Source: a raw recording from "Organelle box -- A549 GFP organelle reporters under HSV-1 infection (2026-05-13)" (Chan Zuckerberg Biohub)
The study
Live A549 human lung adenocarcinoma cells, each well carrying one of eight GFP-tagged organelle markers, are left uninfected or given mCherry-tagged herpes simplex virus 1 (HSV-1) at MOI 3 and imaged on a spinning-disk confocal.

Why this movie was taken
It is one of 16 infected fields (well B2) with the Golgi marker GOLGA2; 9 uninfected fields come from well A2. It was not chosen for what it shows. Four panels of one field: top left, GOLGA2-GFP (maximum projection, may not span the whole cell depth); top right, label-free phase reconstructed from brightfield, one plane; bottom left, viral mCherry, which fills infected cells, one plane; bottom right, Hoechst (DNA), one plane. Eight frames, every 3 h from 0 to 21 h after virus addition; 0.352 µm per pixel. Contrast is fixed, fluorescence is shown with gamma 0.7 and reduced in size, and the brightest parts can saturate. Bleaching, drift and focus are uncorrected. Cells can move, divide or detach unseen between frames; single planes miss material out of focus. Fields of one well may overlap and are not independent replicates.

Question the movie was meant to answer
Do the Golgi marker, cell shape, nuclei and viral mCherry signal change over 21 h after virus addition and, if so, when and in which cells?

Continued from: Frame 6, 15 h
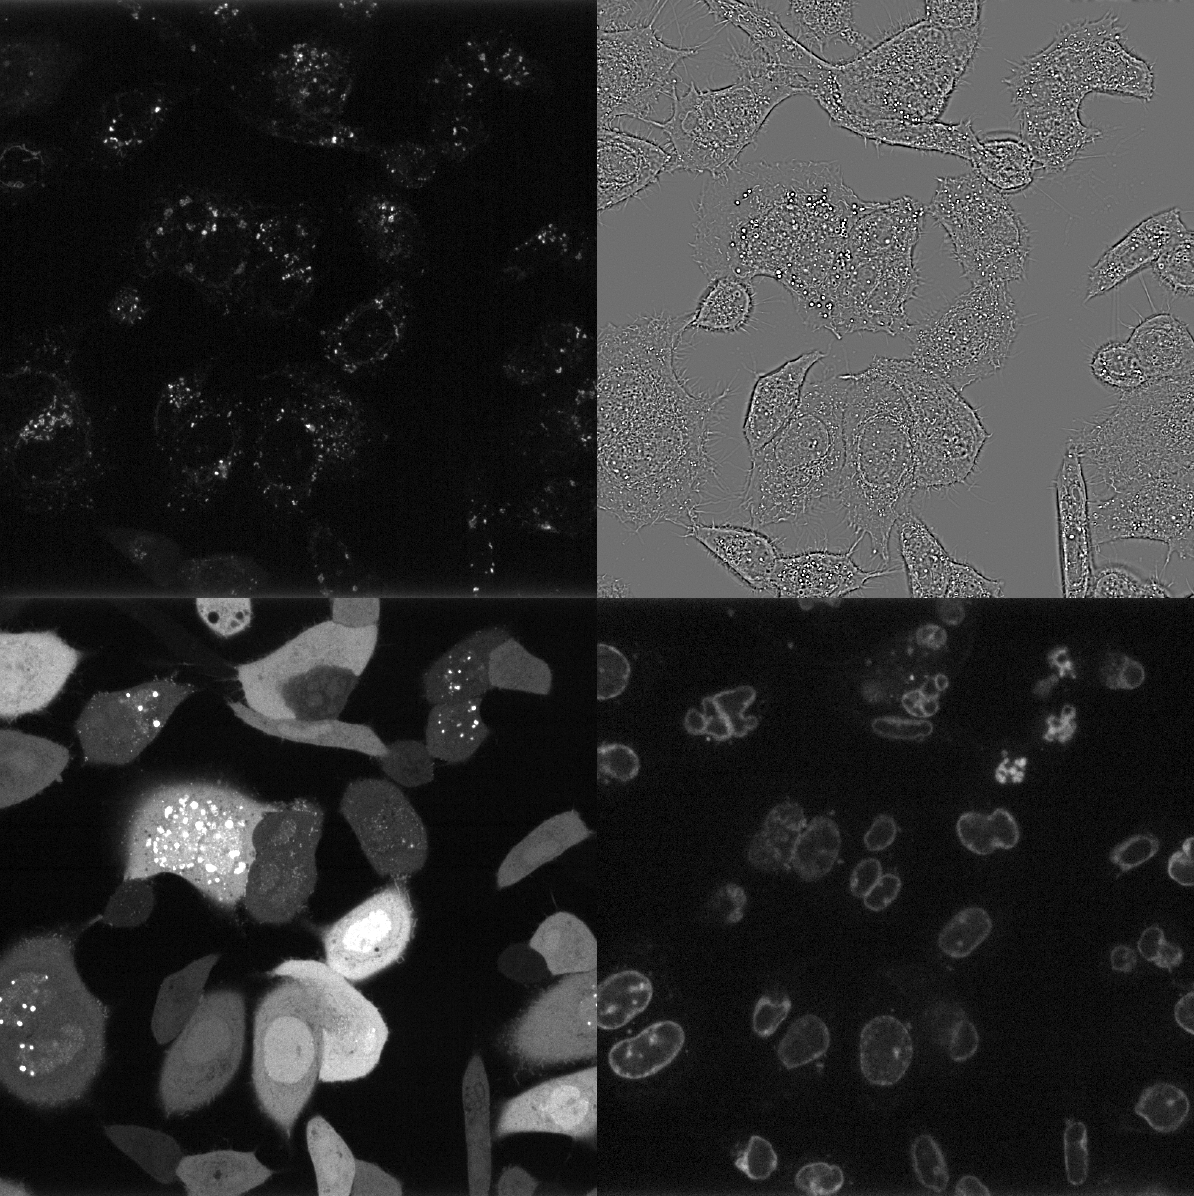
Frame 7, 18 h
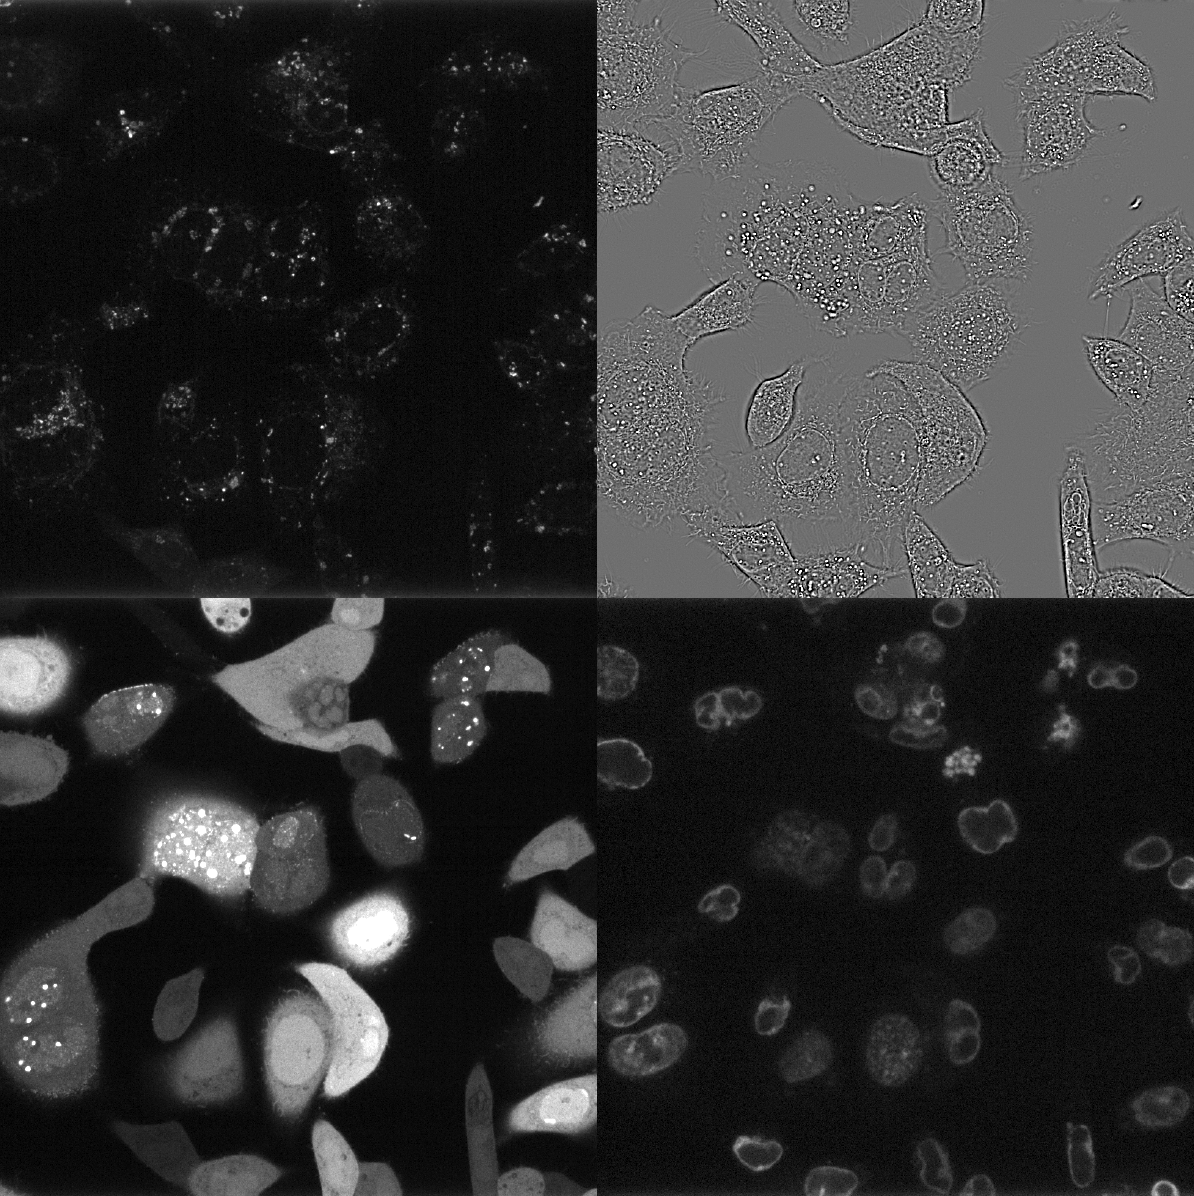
Infected cells now concentrate viral mCherry in their nuclei more widely, while their Golgi stays dispersed. Nuclei stand out from cytoplasm in the crescent cell, several right-hand cells and the lobed nucleus of the dim cell lying against the long upper cell, probably as tagged protein gathers where viral DNA replicates. In the oval cell right of centre, mCherry traces a thin line around the nucleus with two dense rods; accumulation at the nuclear envelope is plausible. Several Hoechst rims blur, including the teardrop-shaped cell's, which more probably reflects a shifted focal plane than chromatin spreading back.

The late-positive rounded cell has spread and now meets the large left binucleate cell with no visible mCherry border. Mixed contents would explain its roughly threefold jump in brightness, but overlap of two cells with matching expression would look the same. The central binucleate cell still keeps a sharp border. Its round, refractile bodies, probably lipid droplets, stand out clearly; similar bodies were there before any mCherry and do not line up with its mCherry foci.

The total signal in GOLGA2 puncta holds near its 15 h level, so no further marker loss is evident. The grape-like nucleus persists in a still-attached cell, and cells remain largely adherent.

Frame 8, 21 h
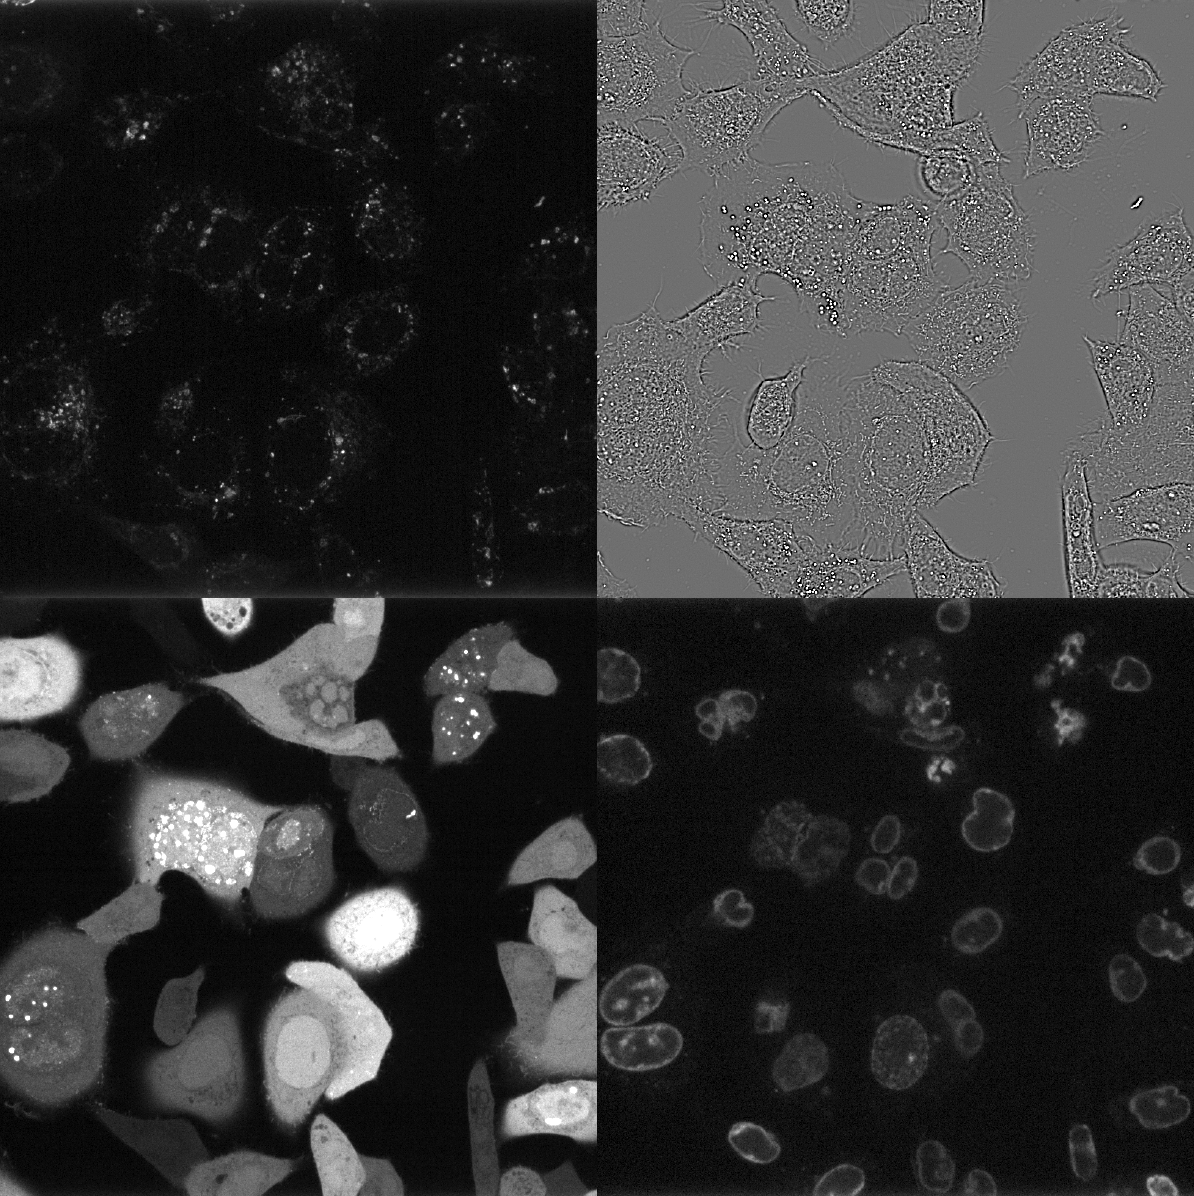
At 21 h infected cells are still remodelling internally, without widespread lysis. The central binucleate cell keeps the same outline, but mCherry now shows more strongly across its thin margin, from further accumulation or a lower focal plane. Dense foci persist over its nuclei while the clearest refractile bodies lie near its edges, so the two are probably different structures. In the dim cell lying against the long upper cell, mCherry fills the swollen lobes of the nucleus, consistent with tagged protein accumulating in a severely deformed nucleus.

The late-positive cell is now brighter than the large left binucleate cell, with a clear boundary, so the fusion suggested at 18 h now looks unlikely.

The grape-like DNA has drawn together into fewer clumps covering about half the area in a still-rounded cell, favouring nuclear fragmentation and probably cell death. A small spindle cell's Hoechst turns ragged, from damage or focus. GOLGA2 stays scattered in perinuclear rings and patches and its punctate signal drops by about a fifth, with no ribbon recovery visible, while most cells remain adherent and some spread further.

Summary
A549 cells began with spread bodies, smooth nuclei and mostly compact juxtanuclear Golgi (0 h). HSV-1 infection then unfolded over very different schedules. mCherry first appeared clearly in one binucleate cell at 3 h, with a trace in two rounded cells, in about ten cells at 6 h, roughly twice as many at 9 h and nearly all by 12 h. Many cells contracted or rounded at 3–6 h, so that cell cover fell from about 75% to 63% of the field, then most spread again by 9–15 h. In positive cells GOLGA2 ribbons broke into puncta, perinuclear rings and patches from 3–6 h, and almost everywhere by 15 h; total marker signal halved by 9 h. Hoechst moved to the nuclear rim from 6 h and nuclei enlarged by roughly 40% by 12 h, as expected if viral replication compartments expand and displace host chromatin (PMC6832731). mCherry foci lay over some nuclei from 6–9 h, and from 12 h some nuclei filled more evenly. By 21 h one rounded cell's DNA had broken into clumps, suggesting death, but most cells stayed attached and no ribbon had recovered. Apparent fusions remained unproven, and one looked unlikely by 21 h.

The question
Largely answered. All four features changed. mCherry rose from 3 h, cell by cell, reaching nearly all cells by 12 h and brightening to 21 h. Contraction began by 3 h, alongside the first mCherry, was widespread at 6 h, included mCherry-negative cells and largely reversed. Golgi dispersal was clear in several positive cells at 6 h, while many negative cells kept compact clusters; it lagged strong expression in the central binucleate cell until 12 h. Hoechst rims appeared at 6 h and were common by 9–12 h. Two uninfected fields showed no mCherry, kept spreading, rounded only a few cells, some clearly in division, kept mostly compact Golgi with nearly steady total GOLGA2 signal, and gained neither common Hoechst rims nor enlarged nuclei; a second infected field repeated the main changes. These changes therefore go with infection, and bleaching does not explain the GOLGA2 loss. General Hoechst dimming also occurred without virus. Limits remain: controls come from one other well whose handling is not described, 3 h sampling blurs onset, and a focus shift at 18 h blurs some nuclei.

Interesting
1. Early rounding was reversible, and some cells contracted before detectable mCherry. The uninfected fields did not do this, so the virus inoculum is the likely trigger, but entry, early gene products or handling of the infected well could each act. The reversal is certain, the cause is not. Compare mock and UV-inactivated virus, imaging every 10 minutes.

2. mCherry took different nuclear forms. The teardrop-shaped cell went from foci to a nucleus-wide fill (12–15 h), while the large left cell kept separate foci through 21 h. These could be merging replication compartments versus stalled infection or protein aggregates. The difference is clear, its meaning uncertain. Stain ICP8, label new viral DNA and add a polymerase inhibitor.

3. Several upper nuclei became clumped or multilobed, and mCherry filled the lobes of one. In the upper right group this followed a mitosis-like cell at 6 h, and the two cells near its place both kept clumped DNA and similar mCherry foci, so faulty division during infection is possible; viral damage to the lamina or Hoechst phototoxicity could also produce it. Uninfected cells imaged with the same dye divided normally, which weakens phototoxicity alone. Confidence is low to moderate. Track a lamin marker and a mitotic reporter, with Hoechst-free controls.

